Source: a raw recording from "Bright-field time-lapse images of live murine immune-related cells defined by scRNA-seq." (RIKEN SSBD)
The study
Single live mouse cells were filmed, then isolated by an automated cell picker and profiled by single-cell RNA sequencing, which gave each cell its type. One set covers three cell lines (T cell, leukemia, hematopoietic progenitor); the other covers primary blood CD4+ T, CD8+ T and B cells.

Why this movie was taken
It is one of many recordings pairing a live cell's appearance with its sequencing-defined type. This cell was assigned to the T cell line; the lines were apparently imaged as a mixture (inferred from the file name). No treatment, stimulus or control is recorded; medium, temperature and substrate are unknown. Greyscale bright field, Nikon Ti2-E, 20x objective, one focal plane, no fluorescent marker: brightness is optical contrast and depends on focus. Single panel, 30 frames, 1 min apart, 0 to 29 min. The field is a 32 x 32 µm crop, enlarged 4x from 100 x 100 px (0.08 µm per pixel as shown; true sampling 0.32 µm), with fixed contrast and no frames dropped or averaged. The crop appears re-centred on the cell in each frame (inferred), so travel across the dish cannot be read. It may be uneventful.

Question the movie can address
What do the cell's outline, size, surface and internal texture look like over 29 min, and do they change?

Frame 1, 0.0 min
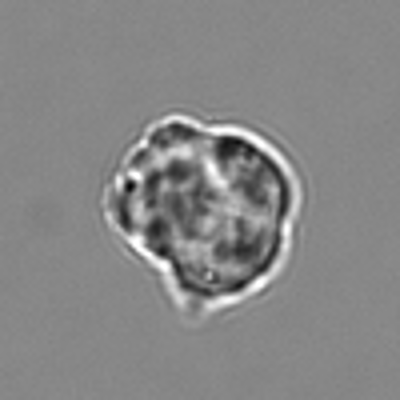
This is a single cell from a mouse T cell line, a proliferating lymphoid cell in which a large nucleus usually takes up most of the volume inside a thin shell of cytoplasm. Beneath the membrane, an actomyosin cortex sets the shape. Where it contracts evenly the cell rounds up, and where it weakens or actin polymerises locally, the surface bulges into blebs, ruffles or short protrusions. Mitochondria, vesicles and lipid droplets crowd the cytoplasm and, with the nucleus, give the unstained interior its texture. The recording asks how stable this shape and texture are over 29 minutes in a cell later typed by its RNA, with no recorded stimulus.

The cell now looks intact and probably alive, with a sharp, continuous boundary. It is about 14–15 µm across, large compared with a resting blood T cell and in keeping with a growing line. Its cortex is not uniformly tensed: one side is smoothly rounded, while the opposite side carries low bulges, and a small, faint projection extends from the lower margin beside an indentation. This asymmetry could reflect polarity or blebbing, which one frame cannot separate. A compact, refractile granule lies near the bulging edge, possibly a lipid droplet or vesicle. The nuclear boundary cannot be traced confidently, and nothing clearly indicates mitosis.

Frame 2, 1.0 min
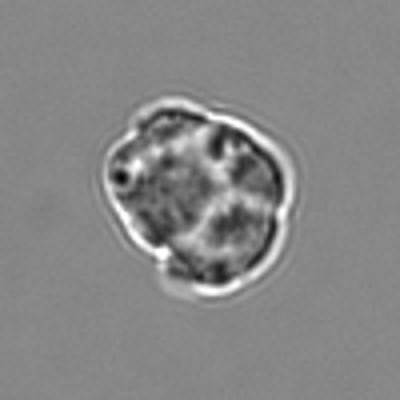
The cell is actively remodelling its surface: within one minute the cortex has reshaped several places, while overall size stays about the same. The small bulges around the refractile granule have given way to a smoother, broader contour, and the neighbouring bulge now stands out as a wide, low lobe. The pointed projection at the lower margin has become a blunt, faint flap beside a sharper notch. Such quick local changes suggest cycles of cortical weakening, pressure-driven bulging and actomyosin recovery, though actin-driven ruffling would look similar at this sampling. Their speed makes a fixed polarised shape less likely.

The granule persists just beneath the membrane, so it is a useful landmark. The rest of the interior has rearranged, with a curved boundary now partly enclosing a rounded, finely textured region on the granule's side. This could be the nuclear edge, but cell rotation or a focus shift could also have revealed it.

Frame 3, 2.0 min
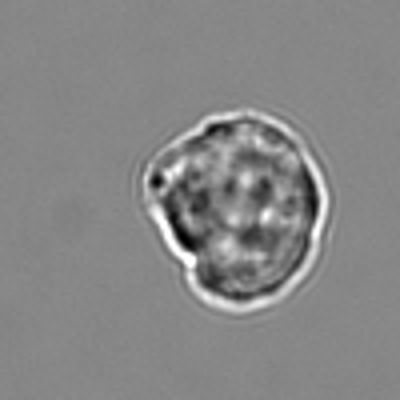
The cortex keeps remodelling, but it now seems to do so around a more stable stretch of cell edge. The upper lobe has flattened into an almost straight flank, while the faint flap beside the notch has become a rounded, fully outlined bulge. Flattening in one place and filling in another, with overall diameter still near 15 µm, fits cytoplasm shifting under cortical tension, though one focal plane cannot measure volume.

The notch persists about 7 µm from the granule, and the margin between them stays taut. The notch may mark a locally contracted or stiffer cortex, or simply a fold between lobes.

These landmarks rotate only slightly, so in-plane turning cannot explain the interior's change from a curved boundary to scattered patches. Organelle movement, tilting or altered focus remain possible. The boundary's loss weakens my earlier suggestion that it was the nuclear edge, which still cannot be located confidently.

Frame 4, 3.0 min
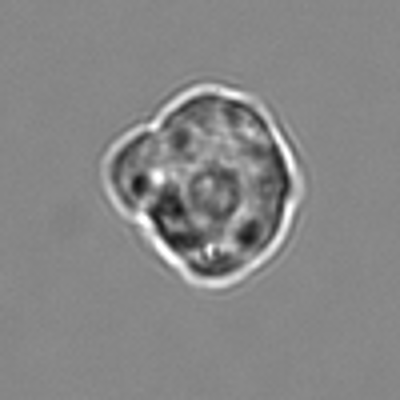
The cell has pushed out a broad new lobe on the granule's side, and an earlier bulge has subsided. The lobe's edge stands only about 1 µm farther from the cell's centre, while the granule lies about 1 µm deeper, so the gap between them has grown to roughly 2.5 µm. The granule therefore did not ride with the advancing edge. The lobe is smooth and rounded, about 7 µm wide, with an indentation on either side. That shape favours a pressure-driven bleb, with cytoplasm flowing in where the cortex yielded between stiffer neighbours. An actin-driven protrusion remains possible.

Part of the change is probably turning of a loosely attached cell. The granule, the outline and the interior pattern all shift counterclockwise, by something like 10–35°. The taut flank stays straight, but the notch at its far end has softened to a slight angle as the adjoining bulge flattened. The notch was therefore probably a transient fold rather than a lasting constriction.

A ringed body about 4 µm across now shows centrally. It is small for a lymphoid nucleus, so it may be a nucleolus or a vacuole. With several dark bodies appearing alongside it, a change in focus or tilt could have revealed it rather than new assembly.

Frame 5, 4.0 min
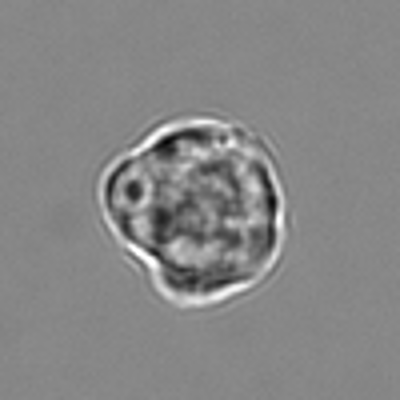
The cell has stopped extending its new lobe and is blending it into the cell body. A dark inclusion about 1.5 µm wide stays about 2.5 µm behind the lobe's edge, while the indentation above softens and the one below is lost into a smoother margin. This suggests that the pressure-driven bulge has stalled and its neck has relaxed, probably as cortex reassembles beneath the membrane. Bleb retraction is not yet evident.

Farther along, the former taut flank now ends in a sharp notch beside a bulge, so folding has returned near where it softened a minute ago. The opposite side has flattened, and a short stretch above it has a blurred, granular edge. That could be a small ruffle or bleb, or membrane lying out of focus.

The inclusion is probably the granule followed since the start. It lies at the same depth and within about 1.6 µm of its last position, but now looks wider and ringed, as a droplet or vesicle would slightly out of focus. It can still serve as a landmark. The central ring has given way to mottling, so its identity remains unsettled. With the outline enclosing about 7% less area than a minute ago, tilt or a focus change is likelier than organelle loss.

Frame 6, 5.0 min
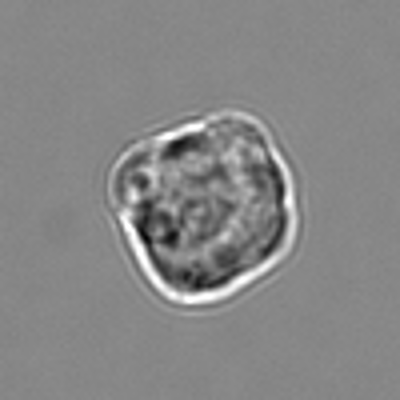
The cell has inflated a second lobe while pulling its notched margin straight, so cortical yielding and tightening are occurring at the same time in different places. The granular patch of edge seen a minute ago is now a smooth, rounded lobe about 5 µm wide that has advanced roughly 1 µm. This favours a young bleb there over out-of-focus membrane, although a broad actin-driven protrusion would look similar. Across the cell, the notch and its neighbouring bulge have merged into a straight, taut flank, as expected if the local cortex tightened or the fold opened.

The older lobe persists, its dark inclusion still about 2.3 µm behind the edge, but a sharp step again separates it from the taut flank. My reading that it was blending into the body was therefore premature. Both lobes have fainter rims than the flanks, perhaps because they are thinner or lie at another height. Overall diameter remains near 15 µm, consistent with redistribution of cytoplasm rather than swelling.

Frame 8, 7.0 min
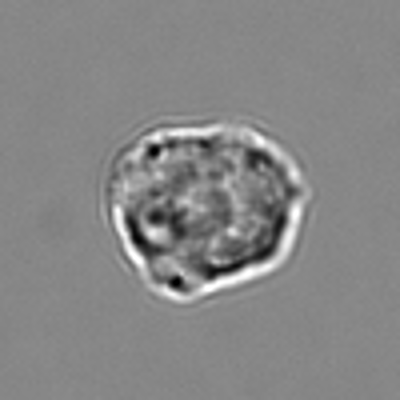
The cell has reabsorbed its younger lobe and then apparently turned as a unit. First the smooth lobe drew into an angular corner between straight flanks, which suggests cortex reassembled beneath the bulge and contracted. That collapse within about a minute fits bleb retraction, though folding of an actin-driven protrusion could look similar.

Over the second minute, three dark granules, probably lipid droplets or vesicles, shifted about 1.4–3.2 µm relative to the cell's centre, all in the same clockwise sense, while the outline and the interior pattern both turned about 14°. If they are the same granules, this points mainly to in-plane rotation of a loosely attached cell rather than separate organelle transport. Their unequal shifts leave room for some internal flow or tilt.

Reshaping continued too: the older lobe merged into a faint, rounded margin, a small tip appeared at the corner across the cell, and a clear pocket containing one granule formed a low bulge. The cell still spans about 14–16 µm, so nothing indicates swelling.

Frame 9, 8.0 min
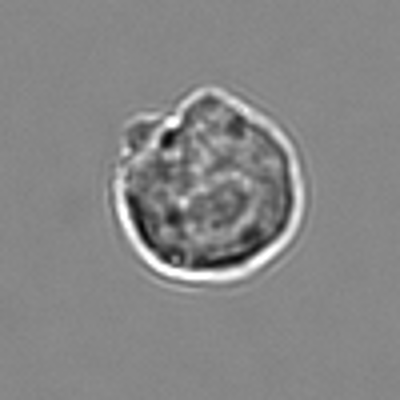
The cell has moved its protrusive activity to another stretch of cortex while the rest rounds up. The lower bulge, granule pocket and opposite tip have been absorbed into a smooth, continuous arc, as expected if actomyosin re-tensed the cortex there. Meanwhile, a blunt peak has risen along the upper margin, and beside it a thin-walled bulge about 3–4 µm wide stands outside a distinct line continuing the cell edge. That line could be old cortex left behind as membrane detached, which would favour a bleb, or the edge of a flap overlapping the cell at another height. The outline now encloses about 5–7% more area, so the new protrusions are not fully balanced by retraction within this plane. Cytoplasm may also have come from above or below it.

The three candidate granules do not share a rotation this time, so turning alone cannot explain the new shape. An oval region about 5 µm across is now partly outlined inside the cell. It could be a nuclear subregion or a vacuole, and a focus or tilt change may have revealed it.

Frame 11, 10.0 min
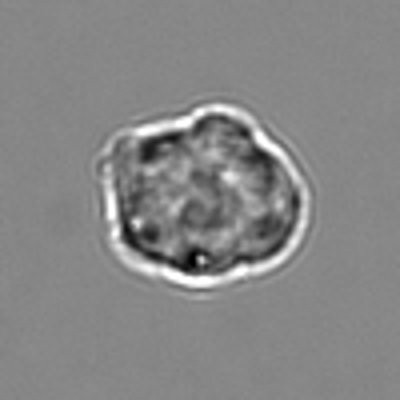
The cell has incorporated its thin-walled bulge into the main body, then started rounding out a new lobe from the neighbouring peak. Over the first minute the line across the bulge's base broke into fragments, and by the second it was gone, leaving a broad corner. This fits a bleb whose old cortex is dismantled as new cortex assembles under the advanced membrane. However, a faint pointed fringe extended about 2 µm beyond the bulge and disappeared within a minute, so a thin actin-driven flap remains possible.

The peak first flattened, then became a smooth lobe about 5 µm wide with indentations on both sides, while shallow folds returned to the lower margin. The smooth arc there was therefore only a brief relaxation. The cell is now about 16.5 by 14 µm, mostly lengthened from side to side, with its lower-right end standing nearly 1 µm beyond the mean radius. The outline encloses about 4–5% more area than two minutes ago. That could be slight flattening or a focus change; one plane cannot show whether volume rose.

The oval region stayed outlined for another minute before blurring. Its persistence makes a real internal structure likelier, though its identity remains uncertain.

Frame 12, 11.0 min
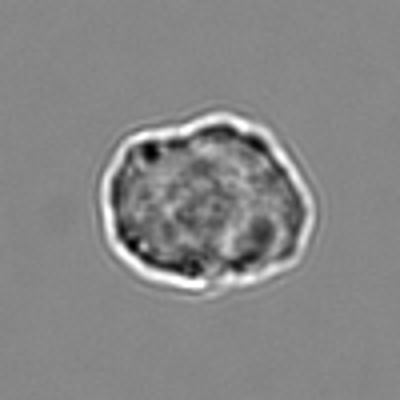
The cell is drawing in its upper lobe while re-tensing the side that was a faint corner. The lobe has sunk from a rounded dome nearly 2 µm above its shoulders to a low peak about 1 µm high, and the right-hand indentation has become shallower. Such partial withdrawal within a minute of rounding out fits a bleb whose new cortex has begun to contract; blebs in other cells often retract over a minute or two. The former corner is now a smooth, strongly outlined arc, suggesting the merged bulge has become part of the main body.

The lower folds have changed too: the edge is interrupted over about 1–2 µm, with a faint arc just outside. This could be a small bleb or overlapping membrane. The cell still spans about 17 by 14 µm, which gives no sign of lysis.

Inside, a dark body about 2 µm wide near the lower flank has sharpened while the central texture has become finer, changes that tilt or focus could produce.

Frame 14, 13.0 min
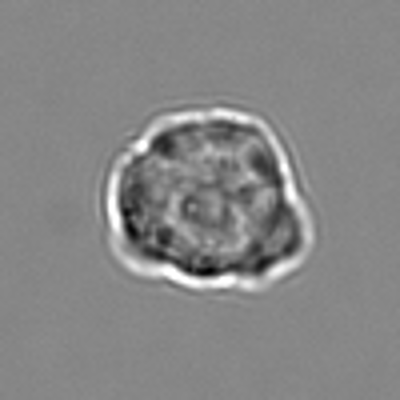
The cell finishes absorbing its upper lobe, then within the next minute bulges more strongly on both lower sides, so cortical relaxation still moves around the surface. By 12 min the peak has merged into a broad rounded shoulder, which supports bleb withdrawal. By 13 min a lobe stands out at the lower right below a new indentation. This end of the cell was already prominent, and it has advanced only about 0.5 µm while the flank above drew inward by about as much. Flank contraction may therefore account for part of the lobe's prominence, and the sharper lobe is probably not an entirely new bulge.

The lower fold sharpened at 12 min and then largely opened, while a pinched fold formed beside the upper granule and a low, thick-rimmed bulge appeared at the lower left, about 0.7 µm beyond the earlier edge. That bulge could be a bleb or out-of-focus membrane. The cell spans about 16.5 by 14.5 µm, with no clear swelling.

A central, partly ringed body about 4 µm across was clear at 12 min and is still partly outlined. Its recurrence makes a persistent structure likelier, perhaps a nucleolus, although tilt or focus still governs what is seen.

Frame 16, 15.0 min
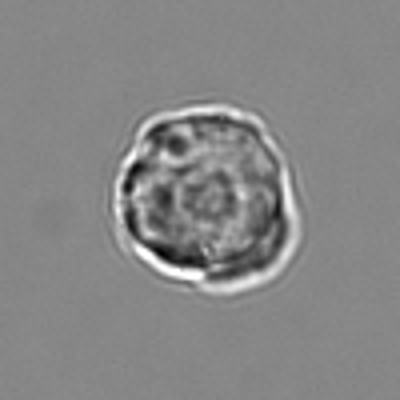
The cell smooths most of its previous bulges, then leaves one stretch of surface standing outside its apparent old edge. At 14 min the lower-left bulge had flattened into a taut margin. The right lobe had lost its indentation but remained as a blunt lower-right corner holding a dark body, while a small peak and an angular corner appeared on the upper and left sides. Both of these were gone a minute later, suggesting quick re-tensing by actomyosin. The span is now about 14.5 by 15 µm, and the outline encloses about 6–8% less area than at 13 min. Some cytoplasm has therefore probably shifted out of the focal plane as the cell rounded, unless tilt or focus changed the outline.

At the lower margin a step has sharpened over both minutes. From it, an inner line continues the cell edge, with a crescent about 1–1.5 µm wide outside, reaching into the former corner. This resembles the thin-walled bulge at 8 min and fits membrane detached from old cortex, although an overlapping flap remains possible.

The central body, about 4 µm wide, stays outlined through this reshaping, strengthening the case for a lasting structure. A nucleolus remains plausible, but no nuclear envelope can be traced around it. It also sits within about 1 µm of the cell's centre, so a ring produced optically by the rounded cell is not excluded.

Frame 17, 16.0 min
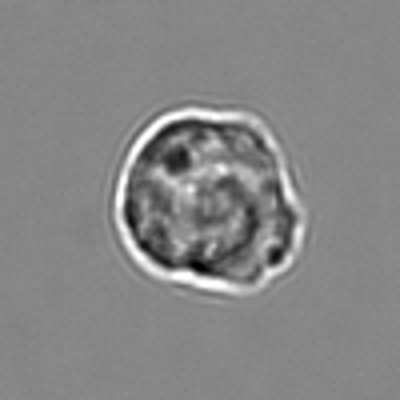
The cell is widening the crescent at its lower margin, turning a thin pocket into part of a broader lobe toward the lower right. The space outside the inner line has grown from about 1–1.5 µm to 2–3 µm, and a dark inclusion about 1.3 µm wide now sits near the lobe's outer edge. An inclusion there would mean that the lobe is open to the cell interior, as expected when old cortex breaks down behind a bleb. However, a similar dark body lay within about 1 µm of this place at 14 min, when this end was a blunt corner. It may have stayed and gone out of focus, so fresh inflow of cytoplasm is not shown. The sharp step has smoothed away, but a new notch beside the inclusion shows that folding continues.

The left side has meanwhile rounded into a smooth arc, probably under renewed cortical tension, and the cell still spans about 15 µm.

The inner line now curves deep into the cell, so at least part of it may be the nuclear edge rather than old cortex. The central body has lost its clear outline, and its identity remains open.

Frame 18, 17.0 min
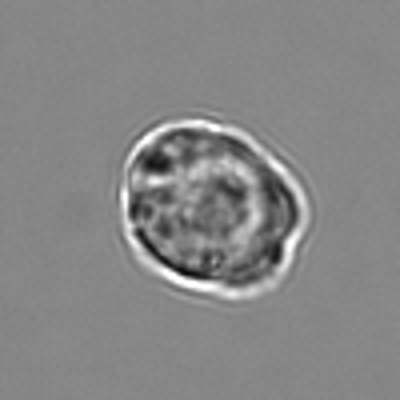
The cell now seems to be contracting unevenly around its newest lobe, splitting it while absorbing its lower part into a smoother margin. The notch below the inclusion has filled out, while a new indentation about 1 µm deep has formed above it, leaving a rounded corner farther up. A dark body remains near the same place beneath the membrane; if it is the same inclusion, the fold formed at a new site instead of turning with the cell. Local actomyosin contraction is likely, though passive buckling is possible.

The upper shoulder has also flattened into a straight flank, leaving the cell about 16 by 13.5 µm along oblique axes. The outline encloses about 6–7% less area than a minute ago, so some cytoplasm may have moved above or below this plane, or the cell tilted. The large dark body at the upper left lies about 1.5 µm closer to the membrane, perhaps carried by internal flow or tilt.

The deep inner line is gone, and a curved band now partly encloses a finely textured region about 6–7 µm across. It could be nuclear, but the changed boundary leaves focus or tilt as strong alternatives.

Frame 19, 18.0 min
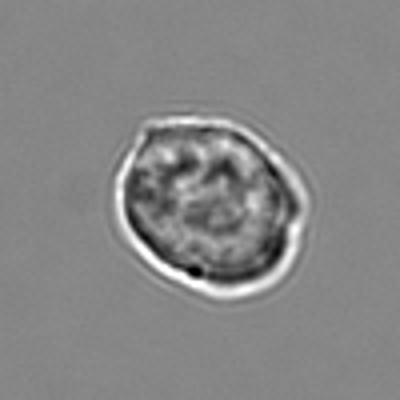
The cell has shifted its deformation to a new patch of cortex while tightening the lobe it was splitting a minute ago. The smooth upper-left arc has pulled out into a sharp corner about 1 µm beyond its old edge, between flattened flanks. An angular point suggests locally tethered membrane, an actin-supported tip or a fold; a freely inflating bleb would look rounder. Below the right-hand notch, the faint lobe has become a smooth, strongly outlined arc, consistent with re-tensed cortex. The notch lies about 1 µm higher, leaving a narrower lobe beside it whose inner line persists.

A compact dark granule about 1.4 µm wide now touches a slight dent in the lower membrane. It may be a lipid droplet or vesicle that moved there, or one brought into focus. The upper-left dark body, if the same, lies about 2 µm further inward, opposite to the notch's turning sense, so rotation alone cannot explain both. The curved band has broken up, weakening the case for a nuclear edge, while the span stays near 15 µm.

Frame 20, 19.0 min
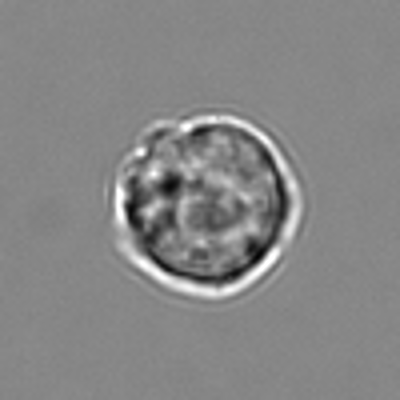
The cell has rounded most of its body while its surface loosens into small bulges near the former upper-left corner. The right-hand notch and its inner line have disappeared into a continuous, strongly outlined margin, and the cell is now about 15 by 14 µm instead of obliquely elongated. This fits renewed cortical tension across most of the surface. In place of the corner, a faint-rimmed bulge about 4 µm wide stands roughly 1 µm out between two indentations, with a smaller bulge beside it. Local cortical yielding after the point collapsed could produce such blebs, although a folded, actin-supported ruffle remains possible.

The lower granule is no longer at its dent. The upper-left dark body, if the same, lies about 2 µm away, so tilt, partial rotation or internal flow may have contributed. An oval central region about 4–5 µm across is outlined again, supporting a recurring internal structure, but it still cannot be identified as nuclear.

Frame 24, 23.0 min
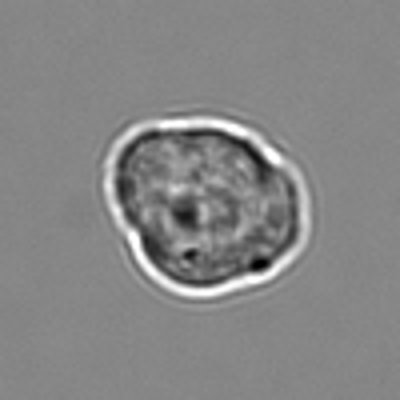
The cell passes its protrusive activity clockwise around the cortex, from the former upper-left bulges to the top and then the right. By 20 min those bulges had retracted into a smooth edge and a small peak stood at the top. The peak rounded into a lobe about 5 µm wide at 21 min, then merged into a broad shoulder at 22 min. At the same time a new bulge rose on the right, outside a dark line continuing the cell edge, possibly old cortex. Within the next minute the line faded and the bulge opened into a lobe about 9 µm wide. This fits a growing bleb, helped by flank contraction at the flanking indentations.

The opposite, upper-left end lengthened too, by nearly 1 µm, leaving the cell about 17 by 13 µm and its outline enclosing about 8% more area in that minute. The rim stayed equally sharp, so focus alone is an unlikely cause. The cell probably flattened or spread along this axis, though one plane cannot measure volume.

Two dark bodies near the lower margin stay nearly in place, and the cell as a whole turns back and forth by less than 20° between frames, so rotation cannot have carried the protrusion round. Travelling cortical weakness is possible, but separate blebs could give the same sequence, since one frame a minute can skip a whole expansion. The lower granule's fading and sharpening in place make focus or tilt the likelier reason it seemed lost at 19 min.

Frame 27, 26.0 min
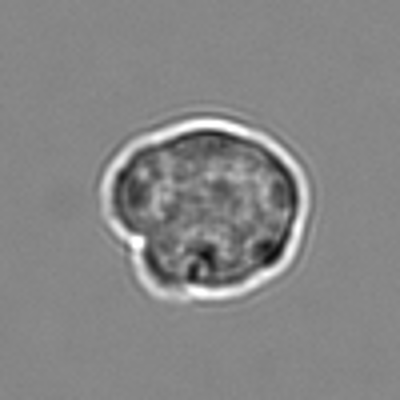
The cell withdraws its broad right-hand lobe, then folds the opposite side, rocking in place as it does so. By 24 min the lobe's upper indentation had opened, the left edge had drawn straight and the outline had turned about 10° clockwise. A minute later the right side formed a smooth arc, as expected if new cortex beneath the bulge had regained tension, while a sharp cleft cut into the left flank and the cell began turning back. Local actomyosin contraction could produce that cleft, but so could a fold between two bulges.

In the last minute the cleft, the lower-right granule and the dark body near the lower margin all shifted about 2–2.5 µm counterclockwise. Their agreement, shared by the outline and interior texture, points to the cell turning roughly 20°, carrying its fold along, rather than to separate organelle transport. Such rocking suggests weak attachment to the dish. A faint-rimmed bulge now lies between the cleft and a new step in the lower margin, probably a young bleb, although out-of-focus membrane could look similar. A hooked pair of dark bodies beside that step may be granules or infolded membrane.

The cell spans about 16 by 14 µm, so shape again changes without clear swelling.

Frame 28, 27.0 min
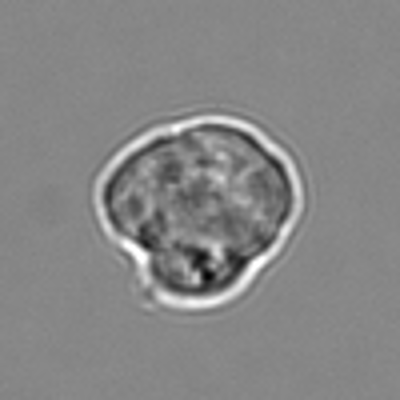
The cell has gathered its lower side into one broad lobe, about 9 µm wide and 3 µm deep, apparently by tightening the surface on either side. The sharp left cleft has opened into a wider concave shoulder, while the lower-right flank has straightened and begun to bend inward. The young bulge and the stepped margin beside it now share a mostly smooth, strongly outlined arc, which suggests that cortex is re-forming under the membrane while pressure still holds the lobe out. Only a short, faint-rimmed stretch and a tiny spur remain near the left shoulder, perhaps a shrinking bleb or folded membrane.

The paired dark bodies lie within the lobe, so it probably contains cytoplasm and organelles. A uropod-like rear is possible, but one minute cannot establish polarity. The lower-right granule, if it is the dark patch now near the lobe's neck, moved about 2 µm clockwise, while the cleft moved slightly the other way. Uneven deformation, tilt or focus therefore explains this minute better than continued turning. The cell spans about 16.5 by 15 µm.

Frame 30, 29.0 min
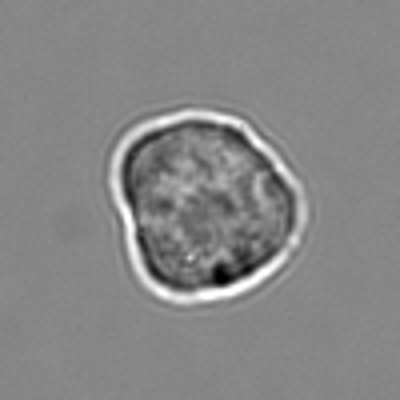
The cell absorbs its lower lobe while turning back a little and continuing to fold and relax elsewhere. By 28 min the lobe, the left shoulder and the dark bodies had all shifted clockwise by about 10–16°, so part of the change is rocking of the loosely attached cell. The shoulder also opened into a shallow concavity and the lobe's right neck into a nearly straight flank, as expected if constriction beside it eased and cytoplasm re-entered the body. A notch cut into the upper-right margin at the same time, then opened into a flattened flank within a minute. The adjoining right-hand edge now has a fainter, rounded rim, possibly another early bulge or membrane at a different height. The lobe's brief life weakens the uropod-like reading.

The paired dark bodies became one compact body. A compact body now touches the lower membrane, but a second dark patch lay nearby a minute ago, so it need not be the same one.

The recording ends with the cell about 15 µm across, intact and with no sign of division or lysis. Its outline encloses only about 5% more area than at the start, within the minute-to-minute variation. Its surface never settled, consistent with repeated, shifting cortical yielding and recovery, though unlabelled frames cannot separate blebbing from actin-driven ruffling. The nucleus remains unidentified.

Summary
A T-cell-line cell sets its shape by balancing internal pressure against tension in the actomyosin cortex beneath its membrane. Where the cortex yields, cytoplasm probably pushes out a bleb; where it re-forms and contracts, the bulge withdraws. This cell seems to repeat that cycle at shifting sites throughout the recording. A broad lobe grew by 3 min and a second by 5 min, which collapsed into a corner within about a minute. A thin-walled bulge appeared at 8 min and joined the body by 10 min, while a neighbouring lobe rose and was absorbed by 12 min. The lower-right end stayed prominent from about 10 to 18 min, as a lobe, a corner and a widening crescent in turn. Later came a sharp upper-left corner at 18 min, a right-hand lobe about 9 µm wide at 23 min and a lower lobe at 27 min, mostly absorbed by 29 min. The cell also rocked in place, turning about 14° clockwise at 6–7 min, 20° counterclockwise at 25–26 min and 10–16° back at 27–28 min, as a weakly attached cell would. It stayed intact at roughly 13–17 µm across, with no division or lysis. In other cells a bleb expands in 10–30 s and retracts over 1–2 min [PMC4632591], so frames a minute apart can miss whole cycles, and the longer-lived prominences are not simple single blebs. Actin-driven ruffling could contribute.

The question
The movie answers this partly. The outline and surface clearly change from minute to minute: the bulged edge at 0 min, squared outline with lobes at 5 min, folded margin at 13 min, cornered and notched edge at 18 min and smoother, angular outline at 29 min all differ. Outlines resemble each other closely over one minute (correlation about 0.6), weakly after five (0.25) and not at all after ten. Size fluctuates without a clear trend: the projected area stays within about 148–170 µm², larger near 9–13 min and from 23 min on, with an 8% rise from 22 to 23 min. Flattening, tilt or focus could explain this, since one focal plane cannot measure volume. Internal texture shifts from coarse patches to finer mottling, with contrast falling by about a third, but tilt and focus prevent a clear reading of organelle movement. Three companion T-line cells also reshape continually, with edge movements of 0.2–0.5 µm per minute against 0.3 here, so this restlessness looks ordinary for the line; none shows the same steady loss of texture. The nucleus and the mechanism of surface change remain unresolved.

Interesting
1. Protrusion seemed to travel clockwise from 20 to 23 min while the body turned back and forth by less than 20° between frames. A moving zone of weak cortex could cause this, as could unrelated blebs. Confidence is low to moderate. Faster 3D imaging of F-actin and myosin, with and without a myosin inhibitor, would test it.

2. Inner lines continued the cell edge beneath bulges at 8, 15 and 22 min, then fragmented, shifted or faded within one to two minutes. They may be old cortex breaking down after membrane detachment. Confidence is moderate for the first and lower for the others, since overlapping flaps or the nuclear edge could look similar. Imaging membrane and actin markers together would distinguish these.

3. A central body about 4 µm wide was outlined at 3, 5 and 12–15 min, and perhaps at other times. Its recurrence suggests a lasting structure, possibly a nucleolus or vacuole. It always lay within about 1 µm of the cell's centre, so an optical ring from the rounded cell is also possible, although a companion T-line cell holds a ringed body well off centre. Confidence is moderate at best that it is one lasting structure and low in its identity. DNA and nucleolar labels with focal stacks would settle this.

